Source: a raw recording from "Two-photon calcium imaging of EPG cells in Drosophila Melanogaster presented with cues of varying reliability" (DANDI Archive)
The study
The authors image EPG head-direction (compass) neurons in head-fixed Drosophila walking on an air-supported ball, with a visual stripe and/or wind as direction cues, to ask how cue reliability shapes the head-direction signal and how cues are combined and learned.

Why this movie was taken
It is one of many recordings, not chosen for what it shows. Adult female, fly 45, 60D05/GCaMP7f; a bright stripe is the only direction cue, in closed loop (it moves with the fly's own turns), before a block pairing stripe and wind. GCaMP7f brightens with calcium. The protocerebral bridge runs across the frame; each half maps the full circle of directions. Top: fluorescence, mean of 12 planes. Bottom: same view, rise above each pixel's 20th percentile in this clip, so steady signal is removed and leftover brain movement can show. 183 frames, three volumes averaged each, about 0.33 s apart, 0 to 59.48 s. Rigid in-plane motion correction only; bleaching uncorrected; fixed contrast; view rotated, perhaps mirrored; no scale. Recorded heading (sampled every 1.5 s): 0 at 0 s, -81 degrees at 1.5 s, then between -75 and -79 degrees to 58.5 s.

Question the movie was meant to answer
How is EPG activity distributed along the bridge, and does it change over time in relation to the fly's heading?

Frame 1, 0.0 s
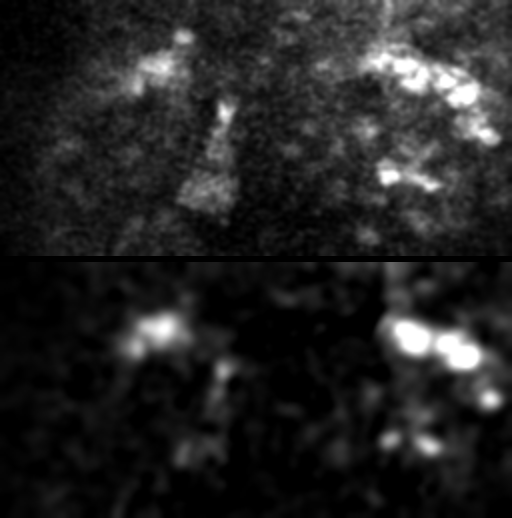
The EPG neurons form the fly's compass. Each has dendrites in a wedge of the ellipsoid body and sends an axon to one glomerulus of the protocerebral bridge. Neighbouring wedges project alternately to the two halves, so one bump in the ellipsoid body appears as two in the bridge (PMC9477501). In other work, recurrent excitation and broad inhibition, partly through Delta7 neurons, confine activity to one bump per half. Self-motion signals carried by PEN neurons shift the bump (PMC5440168), and visual ring neurons anchor it through plastic inhibitory synapses (PMC12724720). Here the closed-loop stripe is the only direction cue, so the recording probes how the bump holds or moves with heading.

The compass is already active in both halves, but unequally. High calcium spans several neighbouring glomeruli along one arm, while the other arm has a weaker, more compact patch. In another recording of this fly, these same two stretches light together, so they are probably the paired bumps, with the imbalance perhaps due to uneven expression, depth or tilt. In that recording the patch below the strong arm also follows the bump, so it may be EPG neurites or cell bodies; the wedge-shaped structure between the arms does not, and I cannot assign it.

Heading is counted from this moment, so its 0 is only a reference. The fly then turns 81 degrees within 1.5 s, and one frame cannot yet show how the bump responds.

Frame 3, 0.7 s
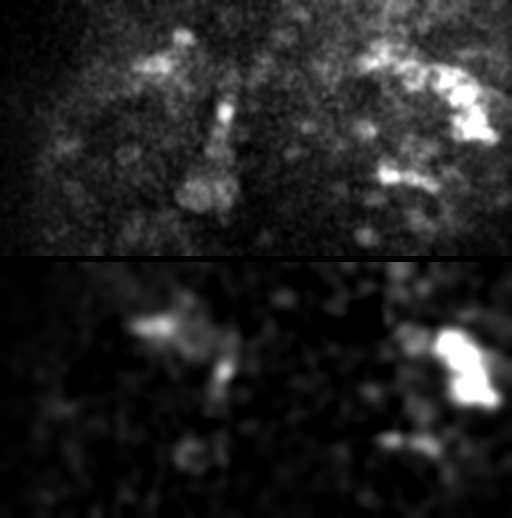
The compass bump is moving along the bridge. In the strongly active arm, EPG calcium drains from the glomeruli nearer the midline while it builds at the lateral end. At 0.3 s the inner group has dimmed and the outer one is filling, and by 0.7 s activity is concentrated laterally. Nearby structures hold their places, so this is a handover between EPG neurons rather than brain motion.

The weaker arm dims, loses its outer lobe and gains a faint haze toward the midline. Paired bumps should travel the same way along the bridge, lateralward in one half and medialward in the other. Measured against this fly's bridge map, both halves have shifted in the same direction by about 30 to 40 degrees by 0.7 s, so the pair is moving together although the weaker member is faint.

The shift falls within the 1.5 s in which the fly turns 81 degrees, and in another recording of this fly turns of that sign move the bump the same way. PEN input probably pushes the bump while the moving stripe also drives it through ring neurons; these frames cannot separate them. The fading inner signal may partly be GCaMP decay outlasting the spiking.

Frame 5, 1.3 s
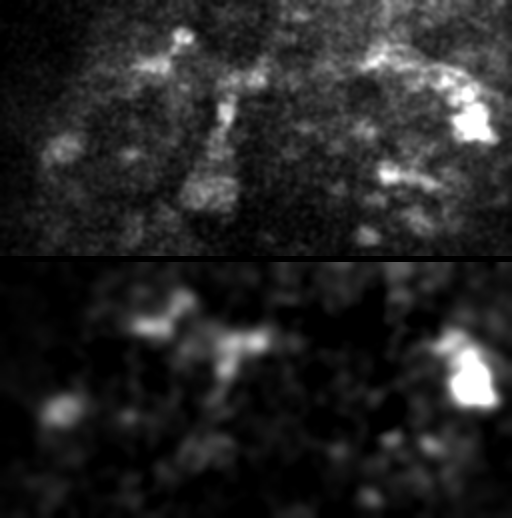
The bump keeps shifting toward the lateral end of the strong arm and now reaches the seam of the compass. EPG calcium drains from the inner part of that arm, leaving a tighter peak in the outermost glomeruli by 1.3 s, while activity appears at two separate places elsewhere. A haze toward the midline at 1.0 s sharpens into a clear patch by 1.3 s, and a spot at the far lateral end of the weaker half about doubles over its level at the start.

Activity at both ends of one half is what a wrapped circle predicts: the outermost and innermost glomeruli serve neighbouring ellipsoid body wedges, so a bump crossing that seam lights both. In another recording of this fly, the same three places light together whenever the bump sits here. Taking both halves together, the bump has moved about 75 to 80 degrees, close to the fly's 81-degree turn, so the compass has followed the turn almost one for one.

The older compact patch stays in place and dims only modestly while the glomeruli beside it fall to a low level. The patch therefore probably mixes the departed partner bump with another labelled process; lingering calcium may contribute.

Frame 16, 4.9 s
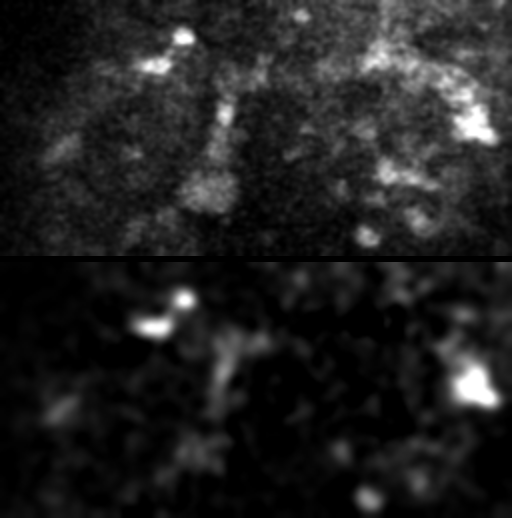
The compass bump has stopped travelling and is being held. The strong arm keeps its peak in the same outermost glomeruli throughout, while the inner shoulder fades unevenly and flickers. Recorded heading is also steady, between -75 and -79 degrees, so the stable bump matches a fly that is barely turning. Recurrent excitation and the nearly still stripe could each hold it there.

The midline patch and the far lateral spot of the weaker half persist to about 3.9 s, then weaken together by 4.9 s. Fading in step suits parts of one wrapped bump, either losing drive or starting to leave the seam. In other work, bump amplitude rises with turning speed (PMC5440168), so a fly that has slowed could have a weaker bump. The strong peak is saturated, so I cannot tell whether it weakened equally.

The compact patch instead brightens and sharpens, and a separate round spot beside it brightens to a plateau. In another recording of this fly that spot is brightest when the bump sits at this seam, so it is probably part of an EPG neuron tuned to the present direction. The structures between the arms stay steady, which argues against a depth shift here.

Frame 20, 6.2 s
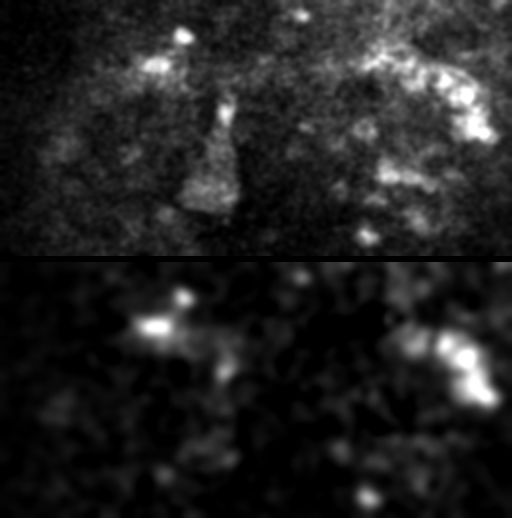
The compass bump is swinging back toward the midline in the strong arm, although the fly's recorded heading barely changes. The outermost EPG glomeruli stay bright, but from 5.6 s calcium rises in the glomeruli just inside them, then further inward, until by 6.2 s a chain of peaks is active. That outside-to-inside order reverses the initial shift. The far lateral spot of the weaker half fades and the midline patch falls to about half its peak, as expected if the bump is leaving the seam. The small focus that remains near the midline lies on a stalk off the arch, not on the bridge, and does not follow the bump. Across both halves, the bump's centre has moved back by about 30 degrees since 4.9 s.

This may have begun by 4.9 s, so slowing is no longer needed to explain the fading there.

In known anatomy one glomerulus covers about 45 degrees (PMC9477501), far more than the roughly 4-degree heading range. The bump may be drifting or broadening on its own, perhaps through unbalanced PEN input or a turning effort that did not rotate the ball, with the stripe holding it only loosely. A brief turn between samples is less likely, since the spread persists past the 6.0 s reading.

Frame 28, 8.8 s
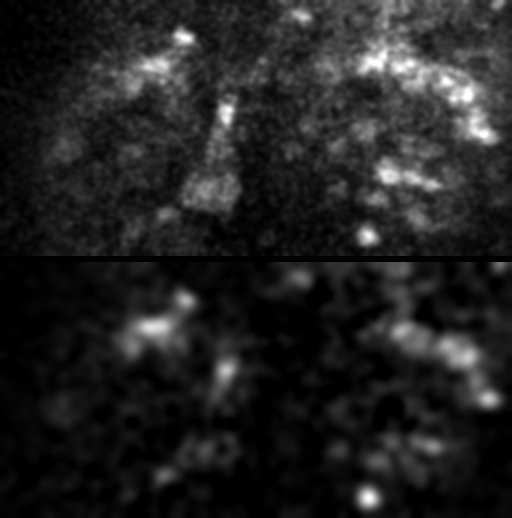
The compass bump keeps drifting toward the midline, with a pause, and then weakens. In the strong arm, the inner glomeruli dim by 6.5 s as EPG calcium concentrates at the lateral end, then refill to 7.8 s as the outermost peak eases. The inner group dims again at 8.5 s, and by 8.8 s the outermost glomeruli have dropped sharply, leaving a flatter, dimmer chain whose balance lies further inward.

The other half agrees. The midline glomeruli and the far lateral spot refill briefly at about 6.5 to 6.9 s, just when the strong arm returns to its tip, and then fall away as the bump moves inward again. Such a joint wobble supports one paired bump hesitating at the seam before leaving it. The bright focus nearer the midline stays constant, but it lies on the stalk off the arch. The compact patch dims slowly and gains a faint lateral lobe by 8.8 s, as a partner moving lateralward would.

Heading stays within its narrow range, so recorded turning does not explain this. Noisy recurrent activity around a loosely anchored bump probably does; less walking drive could lower its amplitude, but walking speed is not given. The structures between the arms are unchanged, so a depth shift is an unlikely cause of the final drop.

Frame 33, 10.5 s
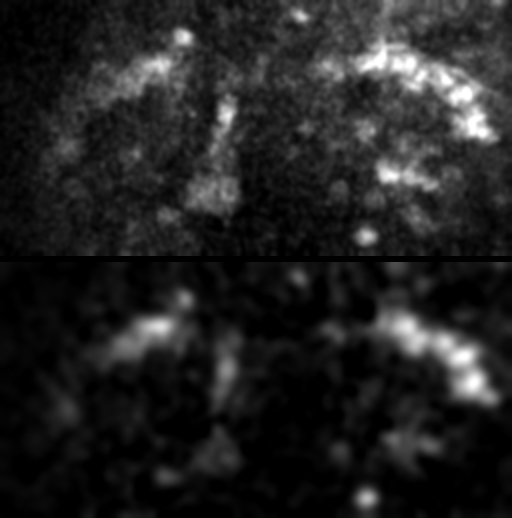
The compass bump recovers without any recorded turn and has now drifted back to about where it stood before the fly's turn. In the strong arm, EPG calcium rebuilds from 9.2 s in the lateral glomeruli, peaking near 10.1 s just inside the far tip rather than at it. By 10.5 s the more medial group has brightened too, so the bump is strong but broad. The structures between the arms keep their brightness, so the earlier weakening looks like a brief dip in bump amplitude. Recurrent excitation probably restored it, perhaps with renewed walking drive.

In the weaker half the compact patch extends laterally as the glomeruli beyond it fill, most clearly at 10.5 s. With the medialward spread in the strong arm, this is the travel expected of paired bumps, so the patch region carries compass signal as well as the other labelled process.

Measured over both halves, the bump's position has returned to within about 15 degrees of its starting value, yet heading is still near -79 degrees. The offset between compass and stripe has therefore changed by nearly the size of the first turn. The medial spread in the strong arm rests on one frame, and this arm has wavered before, so it may not last.

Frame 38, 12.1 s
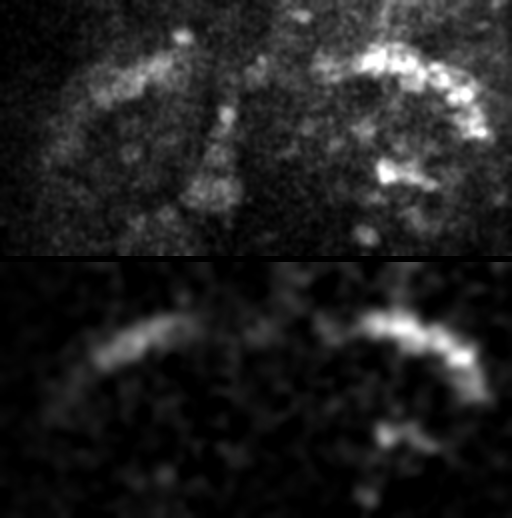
The compass bump stays broad through this interval, and its balance then tips medially in the strong arm. The inner spread does persist, but EPG calcium first swings slightly outward, with the outermost glomeruli bright at 11.4 s. It eases there by 11.8 s and drops by 12.1 s, while the inner glomeruli brighten.

In the weaker half the compact patch and the glomeruli beside it dim to 11.4 s, then the lateral part recovers and reaches further out by 11.8 to 12.1 s, becoming an even band. Medialward in one half and lateralward in the other is how paired bumps travel, which strengthens the case that this stretch carries compass signal.

Heading stays within its narrow range, so this is probably drift of a loosely anchored bump.

The sample itself probably also moves slightly in depth. The stalk between the arms loses about a third of its brightness at about 11 to 12 s and the wedge below it about a sixth, although neither follows the bump in another recording of this fly. Such a shift may explain part of the dimming at the lateral tip and in the compact patch. It cannot explain glomeruli that brighten, so the medial gain in the strong arm and the lateral gain in the other half are more likely to be real.

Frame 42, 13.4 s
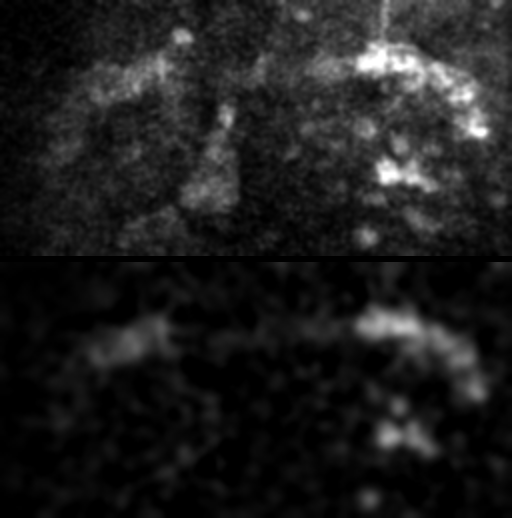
The compass bump weakens, and its balance shifts toward the midline mainly because the outer EPG neurons lose more calcium. In the strong arm the lateral glomeruli are still bright at 12.4 s, then fade through 12.7 and 13.1 s. The inner group keeps nearly all its signal, and by 13.4 s it is the strongest part. This looks like unequal decay of a broad bump rather than a clean handover, since no inner glomeruli clearly gain activity.

The weaker half fades sharply by 12.7 s, then partly recovers by 13.4 s in the same stretch of glomeruli. Its lateral spread does not continue here, but activity in its two-thirds nearer the midline falls most, so its balance tips laterally in step with the medial tip in the other arm.

With heading nearly constant, reduced walking drive or noisy recurrent activity probably lowered the bump. The stalk and wedge between the arms have already settled at their lower level by about 12.4 s, so the depth shift of the last interval can explain little of the later loss. The structure below the strong arm stays bright, but it follows the bump when activity lies medially, so its brightness agrees with the medial balance rather than serving as a control.

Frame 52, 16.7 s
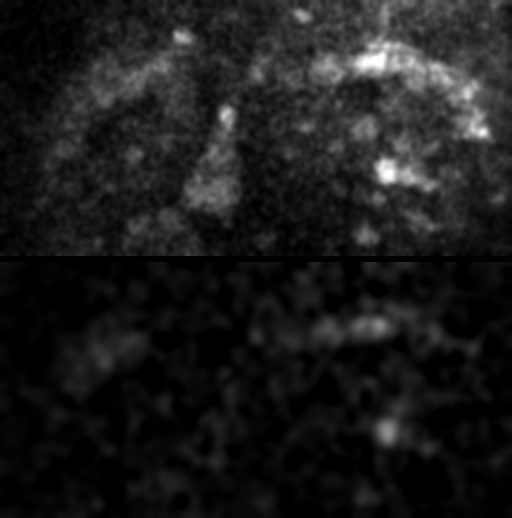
The compass bump drifts further toward the midline in the strong arm and then loses most of its amplitude. The outermost EPG glomeruli dim by 14.1 s, flicker back faintly at 14.4 s, and stay low from 15.0 s. Meanwhile a glomerulus medial to the old group, only a haze at 13.4 s, becomes distinct at 14.1 s and is clearly brighter at 15.0 to 15.7 s. That gain makes this a real shift, not just the unequal decay of the last interval.

In the weaker half, the band loses its medial end and reaches further laterally by 15.7 s, so both halves again move the same way along the bridge. Since the hold near 3 s, the bump has drifted by roughly half a turn of the compass and has passed its position before the fly's turn.

Heading stays within its few degrees, so the bump is probably drifting on noisy or unbalanced drive, with the stripe anchoring it weakly. In another recording of this fly the bump stayed within about 30 degrees through holds of up to 17 s, so such drift is not inevitable when it stops turning.

By 16.7 s both halves are faint, as expected if walking drive fell, though walking is not recorded here. The stalk and wedge between the arms are steady, so a depth shift is unlikely to explain this fading. The arm's remaining raw fluorescence is largely steady baseline.

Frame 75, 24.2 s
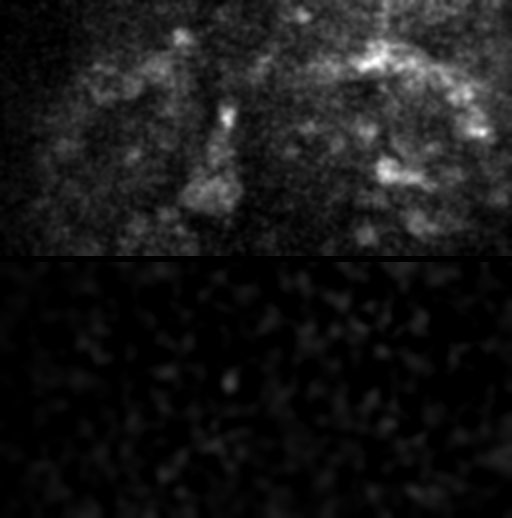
The compass bump fades almost completely without moving away. In the strong arm, EPG calcium stays centred on the same inner glomeruli, flickering between neighbours but still clear at 19.3 s. It weakens from 20.3 s, is only a trace by 22.9 s, and is lost in noise by 24.2 s. The weaker half shows a small patch at 18.0 s and little after 19.3 s. The drift seen earlier has therefore stopped, and what follows is loss of amplitude in both halves.

This takes seconds, longer than GCaMP7f's own decay, so EPG firing probably declines gradually. Heading barely changes; a fly becoming still would fit, since bump amplitude depends on movement in other work (PMC5440168), but walking speed is not given. Lack of turning alone is not enough: in another recording of this fly the bump kept about 70 percent of its height or more through holds of up to 17 s. The compass need not be silent here, because a weak bump present for much of the clip would be subtracted as baseline.

The structure below the strong arm fades too, as it should if it contains processes of the same EPG neurons. The stalk and wedge between the arms hold steady, so neither bleaching nor a depth shift readily explains the loss.

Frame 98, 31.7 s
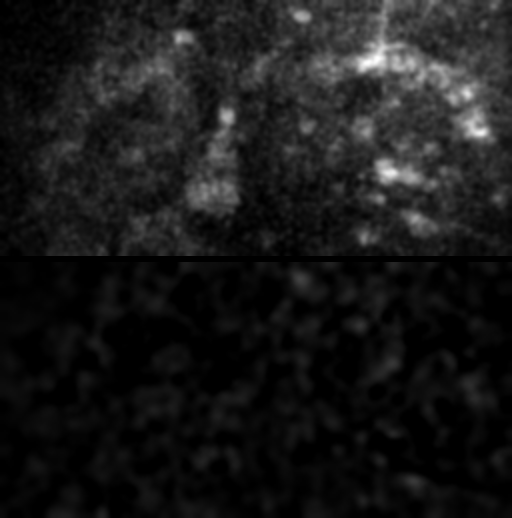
The compass stays in its low state for this whole interval, with no moving bump in either half of the bridge. Faint rises appear near the medial, brightest part of the strong arm from 28.1 to 30.4 s, and briefly toward its lateral end around 29.1 s. They barely exceed the background flicker, the other half shows no rise at matching glomeruli beyond chance, and they are gone or lost in noise by 31.7 s. I would not call them a returning bump.

The raw fluorescence of this arm, of the structure below it and of the stalk between the arms all hold nearly steady. The earlier fade has therefore levelled off at a floor, which fits EPG firing settling at a low rate better than ongoing bleaching or depth drift.

Heading also stays within its few degrees. A fly standing still is the likely cause, but walking is not recorded here. In other work the bump persists in standing flies (PMC9477501). Here the inner glomeruli where the bump faded, and the matching band of the other half, stay about a quarter of their range above their earlier lowest level, whereas most other glomeruli have returned to it. A weak bump may thus persist at its last position, hidden by the baseline subtraction, though the small depth shift near 11 s could leave a similar offset.

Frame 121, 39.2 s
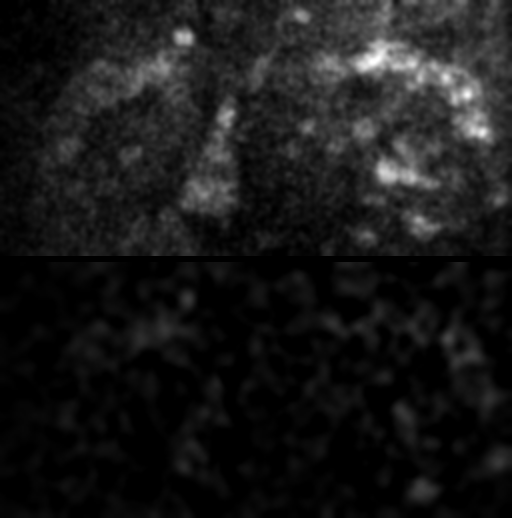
The compass stays in its low state, but weak EPG activity begins to return in places where a bump has been. The faint rise in the medial part of the strong arm at 33.0 to 34.3 s comes with a trace in the matching band of the other half, and is gone by about 35.3 to 36 s. The lateral glomeruli of the strong arm then brighten at 36.6 s and remain weakly raised at 37.9 and 39.2 s. This rise is more sustained, though at most about a sixth of the early bump's height.

By 39.2 s the weaker half also gains a faint band around the old compact patch, as a returning paired bump would. Over this interval the two halves agree in bump position more often than chance allows, which noise or bright tissue alone would not produce. The lateral rise lies near the bump's early position, not the inner glomeruli where it faded. With heading almost unchanged, the stripe could be favouring that position again, but this is a guess.

Small depth shifts remain an alternative for single spots, since some outside the arms brighten too. The stalk and wedge between the arms stay steady, however, so a depth shift is less likely to explain the paired changes.

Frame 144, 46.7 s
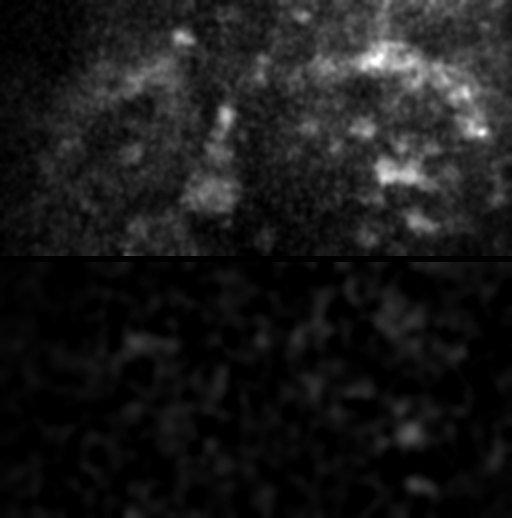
The compass makes one brief, weak return here and then falls back to its low state. EPG calcium in the lateral half of the strong arm is faintly raised at 40.5 s, lost at 41.8 s, then raised again from about 42.8 s, and by 43.1 to 43.8 s it spans several adjoining glomeruli. It shrinks to small foci at 44.1 s and is essentially gone by 46.7 s.

The weaker half joins in. At about 43.5 to 44 s a band appears in its matching glomeruli, together with the round spot beside the compact patch, which follows the bump in another recording of this fly. The two halves point to the same direction within about 15 degrees, well beyond chance. This is therefore a real, paired compass bump near its position at the start of the clip, but only about an eighth to a sixth of its early height and lasting a second or two.

Heading remains within its few degrees, so the fly probably gives the circuit little turning or walking drive, though walking is not recorded here. Noisy recurrent activity, or a short burst of walking without turning, could have lifted the bump briefly.

By 45.4 to 46.7 s the structure below the strong arm gains a small spot and changes shape while the arm dims. This may be separate activity in that structure or a slight depth shift.

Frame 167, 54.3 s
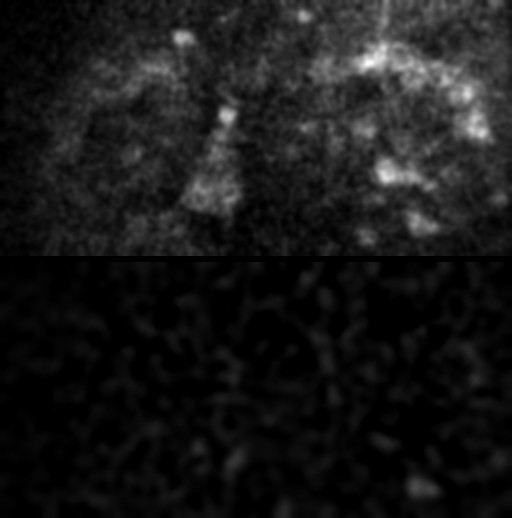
The compass remains in its low state, with one weak surge that does not last. EPG calcium rises at a small focus in the medial part of the strong arm at 51.6 s and spreads across adjoining glomeruli by 52.9 s, but is gone by 54.3 s. No matching rise appears in the weaker half, so a real bump is uncertain; this could be a brief burst of recurrent activity or noise in the brightest tissue. It also lies medial to the surges near 43 s, which weakens my suggestion that they mark one favoured position set by the stripe.

In the structure below the strong arm, the spot from the last note persists to 49.3 s and is lost by 50.3 s, while a separate spot further below brightens at 54.3 s. These changes do not track the arm, so small depth shifts or unrelated local activity could explain them.

The arm's raw fluorescence and the recorded heading stay nearly steady, consistent with a fly giving little walking drive, though a steady weak bump could be hidden.

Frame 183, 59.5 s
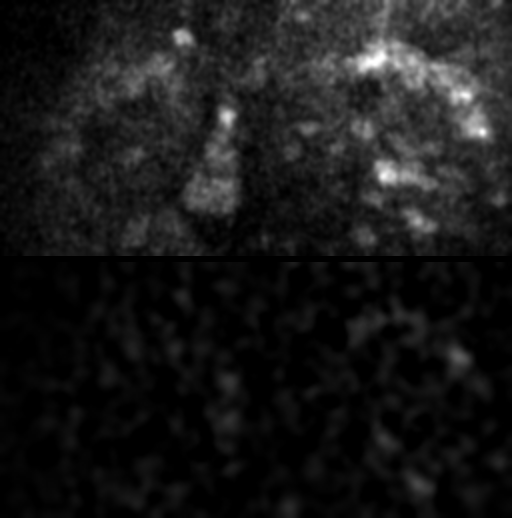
The compass ends the clip still in its low state, with weak, brief rises in EPG calcium but no sustained bump. The outermost glomeruli of the strong arm brighten faintly at 55.2 s, fade through 55.9 s and are lost by 56.9 s. A diffuse lateral rise follows at 57.8 to 58.5 s, and by 59.5 s a small focus stands just inside the tip, with a fainter rise in the medial part. The lateral end has now brightened repeatedly, so a favoured position there remains possible.

The weaker half agrees for part of this time. From about 57 to 59 s faint rises at the compact patch and the round spot beside it point to the same direction as the strong arm, more closely than chance would allow. The support is modest, and the rise at 55.2 s has no such partner, but a weak paired bump surfacing briefly is more likely than noise for the later one.

Heading stays within its few degrees to 58.5 s, so the stripe and self-motion inputs probably change little. Noisy recurrent activity could produce these surges. Slight depth shifts could contribute, though the stalk and wedge between the arms stay steady.

Over the clip, the initial shift fits the recorded turn in both size and timing, whereas the later drift and fading occurred with heading almost fixed. Heading alone therefore does not explain the bump's position or strength.

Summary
EPG neurons carry the fly's compass as calcium bumps, paired across the bridge halves (PMC9477501). Recurrent excitation and broad inhibition shape the bump, PEN input shifts it with self-motion (PMC5440168), and ring neurons tie it to visual cues.

From 0 to 1.3 s the bump moved by about 75 to 80 degrees, matching the recorded 81-degree turn. It reached the seam of the compass, lighting the strong arm's tip, the midline and the far end of the other half together. It was held there to about 4.9 s. It then drifted back, reaching its starting position by about 10.5 s and passing it to lie roughly half a turn from the hold by 15.7 s, with heading within a few degrees. The two halves moved together through most of this.

Activity weakened from about 12.7 s, was faint by 16.7 s and was lost in noise by 24.2 s. Weak, brief rises followed to 59.5 s. Several were paired across the halves, most clearly at 43 to 44 s, so the compass was not silent. Reduced walking drive probably lowered EPG firing, though walking speed is not given. A weak steady bump could also be hidden by baseline subtraction.

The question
The movie answers this partly. EPG activity was a paired bump, strong in one arm and weaker in the other; another recording of this fly shows the same pairing. The distribution clearly changed: medial and central at 0.0 s, lateral by 1.3 to 4.9 s and still mainly lateral at 6.2 s, broad with a medial balance at 13.4 s, medial at 15.7 s, and nearly absent at 31.7 s.

The first shift matches the turn in size and timing, and in the other recording of this fly turns of the same sign move the bump the same way, almost one degree for one. Later drift and fading occurred with heading almost fixed, so heading alone does not explain them. Because of that drift, compass and stripe did not keep a constant offset here.

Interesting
1. The bump drifted by roughly half a turn while heading stayed fixed (about 5 to 16 s). In the other recording of this fly it stayed within about 30 degrees during holds of up to 17 s. The stripe may anchor the compass weakly in this earlier block, or turning effort may have moved the bump without rotating the ball. I am fairly sure of the drift, not its cause. Recording ball velocity and PEN activity, and comparing brighter or dimmer stripes, would test this.

2. Activity faded over seconds (about 13 to 24 s), then resurfaced weakly, up to about a sixth of its early height. The fly may have stopped walking, with small surges from recurrent activity or brief movements. I am confident of the fade, which continued while structures off the bridge were steady, and fairly confident that the surge at 43 to 44 s is a real bump. Walking speed and a calcium-insensitive red marker would settle it.

3. The structure below the strong arm was bright when the inner glomeruli were active and dim when activity was lateral. It followed the bump closely in the other recording too, so it probably contains processes or cell bodies of those EPG neurons. Confidence is moderate, because small late changes did not track the arm. Single-cell labelling would test it.

A small depth shift at about 11 to 12 s, seen in a stalk and wedge that do not follow the bump, adds uncertainty to brightness then.

